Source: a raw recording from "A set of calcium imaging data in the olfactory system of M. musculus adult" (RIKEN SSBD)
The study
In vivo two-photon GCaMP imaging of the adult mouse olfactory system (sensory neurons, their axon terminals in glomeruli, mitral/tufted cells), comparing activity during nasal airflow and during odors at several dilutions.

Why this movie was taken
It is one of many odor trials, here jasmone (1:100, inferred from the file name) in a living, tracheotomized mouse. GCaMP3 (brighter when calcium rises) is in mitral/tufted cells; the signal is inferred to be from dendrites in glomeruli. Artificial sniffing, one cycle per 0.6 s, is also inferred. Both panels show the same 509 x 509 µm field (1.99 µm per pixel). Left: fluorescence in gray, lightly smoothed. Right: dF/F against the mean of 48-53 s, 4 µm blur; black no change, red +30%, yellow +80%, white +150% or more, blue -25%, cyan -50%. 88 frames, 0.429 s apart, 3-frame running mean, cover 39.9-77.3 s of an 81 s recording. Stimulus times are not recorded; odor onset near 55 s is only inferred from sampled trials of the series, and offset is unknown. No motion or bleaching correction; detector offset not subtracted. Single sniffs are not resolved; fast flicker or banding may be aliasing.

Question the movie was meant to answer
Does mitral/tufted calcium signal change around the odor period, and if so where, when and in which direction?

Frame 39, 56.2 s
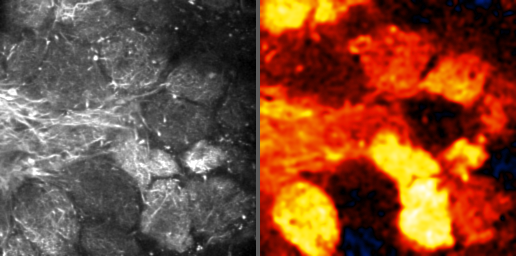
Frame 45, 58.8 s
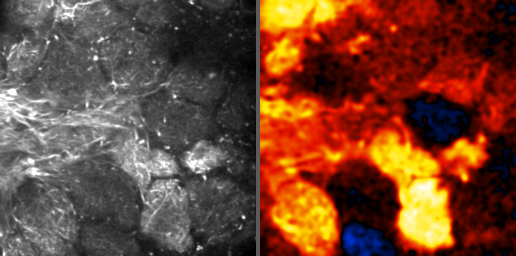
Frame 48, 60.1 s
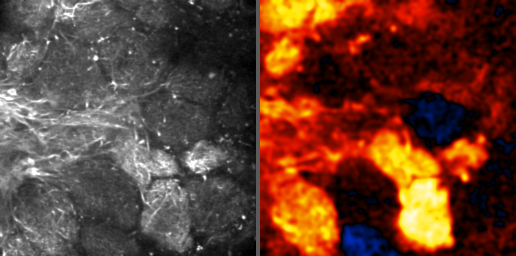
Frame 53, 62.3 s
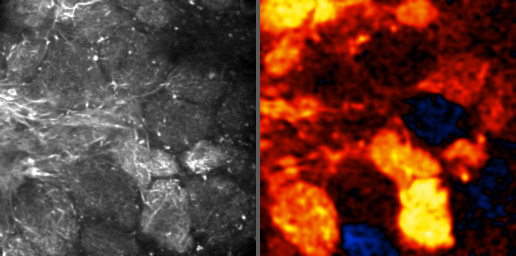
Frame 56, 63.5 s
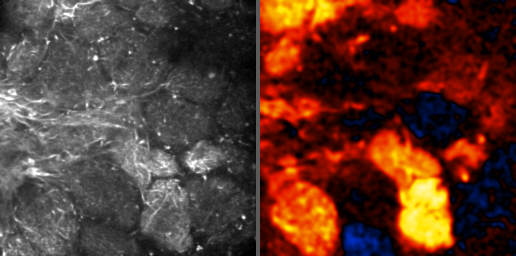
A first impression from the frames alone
Late-recruited glomerulus gains calcium while the main responders collapse. Seen: tufts climb gradually to about 60% by 58.8 s and sag to about 31%. They then rise to about 40% across 67.8-68.7 s, exactly as the strongest responder falls from 42% to 4%, and fade only by about 73 s. Glomeruli at similar depth in the field decline at that time, so scan order does not explain it. Inference: release from inhibition driven by the strong responders, an off-type input, or slow odor clearance at its receptors.

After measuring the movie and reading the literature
Slow glomerulus brightens briefly when odor responses collapse
In three of three trials with one odor in one field, one slow-responding cluster of output-neuron dendrites brightened again for about a second, clearly in two trials and weakly in one, while its strongest neighbours shut down; the cause was not tested.

The cause of this event cannot be tested here: there is one odor, one dilution, one duration, one field, and no recording of sensory terminals. What can be stated is what was seen.

Most responding glomeruli brighten soon after 55 s and collapse around 67.4-68.7 s. One at the left edge near the upper corner climbs to 81% at 58.8 s, sags to 43% by 67.4 s, and rises to 55-57% at 68.3-68.7 s while the strongest responder falls from 91% to 7%; it has faded by 73 s. Of 8 outlined odor-excited glomeruli it alone gains in all three trials, and 3 of the 4 consistently gaining tiles among 100 lie on it.

The gain exceeds the plateau trend by 20, 10 and 16 points, 3.9-7.4 residual SDs. It involves the whole glomerulus while its surround dims. Averaging three frames cannot turn a falling trace into a rising one. Some measurements weaken it. A ripple of 5-7 points, probably aliased sniffing, runs through the plateau, and the gain starts from a low point. In Jasmone_8 the gain is only 3 points raw and stays below an earlier plateau maximum. Nearby structure shifts slightly at offset in all trials, so a small axial movement is not excluded.

Slow kinetics in both directions suggest a drive that outlasts the odor. Persistence alone should not make the signal grow, so either suppression lifts or the receptors pass back through a better concentration. Two other glomeruli, not excited by odor, rise at the same time, which favours release from inhibition (about 40%) over a peripheral cause (about 25%). Against it, the other slow glomerulus does not gain, and the larger of the two risers had lost its suppression before offset and then overshot baseline, which looks more like rebound. The reader's observation stands; its three explanations remain undecided, except that slow clearance alone is insufficient if the response is monotonic.

The nearest paper opened, PMC13066794, reports mitral/tufted glomeruli with offset responses anticorrelated with onset responses. PMC3578271 shows duration-tested OFF cells, and PMC11908152 non-monotonic dose responses. What is left is the mixed form, an excited glomerulus rising again at odor end, in one field. The source paper could not be read and its Fig. S4 may plot it. I rate this a repeatable, modest new case of a known kind.

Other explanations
1. Peripheral: receptors or sensory neurons past their optimum (depolarization block, partial antagonism, non-monotonic dose response) pass back through it as a slowly clearing odor declines. For: slow on and off. Untested. About 25%.
2. Circuit OFF input or intrinsic rebound. For: such responses exist in the mouse bulb and one neighbour looks like rebound. Against: this glomerulus is excited during odor. About 12%.
3. Airflow or valve transient. Flow traces are missing. Against: neighbouring responders and the fibre zone undershoot baseline at the same time. About 10%.
4. Aliased sniff ripple on a slow decay, or a small axial shift. For: ripple of 5-7 points and the structural change at offset. Against: excess of 10-20 points, opposite in sign to the strong responder, in 3 of 3 trials. About 8%.
5. Slow clearance or slow indicator decay alone: gives persistence, not a rise, if the response is monotonic. About 5%.

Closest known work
Nearest: PMC13066794 (passages opened): mitral/tufted glomerular dendrites in Thy1-GCaMP6f mice; distinct glomeruli respond at onset and offset, patterns anticorrelated; its discussion mentions rebound excitation after suppression. Same: signal source and offset-locked gain while onset responders decline. Left as new: one odor-excited glomerulus with a second rise at offset, a mixed form not described in the passages read; its individual traces may include it.
PMC3578271 (opened): juxtaglomerular OFF cells track odor offset when duration is varied; 2% of responding glomerular regions were OFF; some inhibited cells rebound. Differs: cell type, dyes, and the duration test missing here.
PMC11908152 (passages opened): mitral/tufted glomeruli with increasing-then-decreasing dose responses, which its model attributes to interglomerular inhibition. Differs: dose series, not offset.
PMC3610170 (passages opened): apparent offset responses from sniff bursts in awake mice.
PMC8127944, PMC5890244 (passages opened): no matching case in those passages. PMC4585128 (opened): no match for offset terms.

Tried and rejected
Rejected as sole cause: lateral drift, bleed-through and a single-neurite source, clipping, duplicated frames, plateau noise. Not rejected: a contribution from aliased ripple or a small axial shift. Uninformative: gain against size of collapse. Failed: generalization to the other slow glomerulus. Discarded: exact half-time of the gain, because ripple crosses the threshold before offset; order relative to the collapse is not resolved within a frame or two.

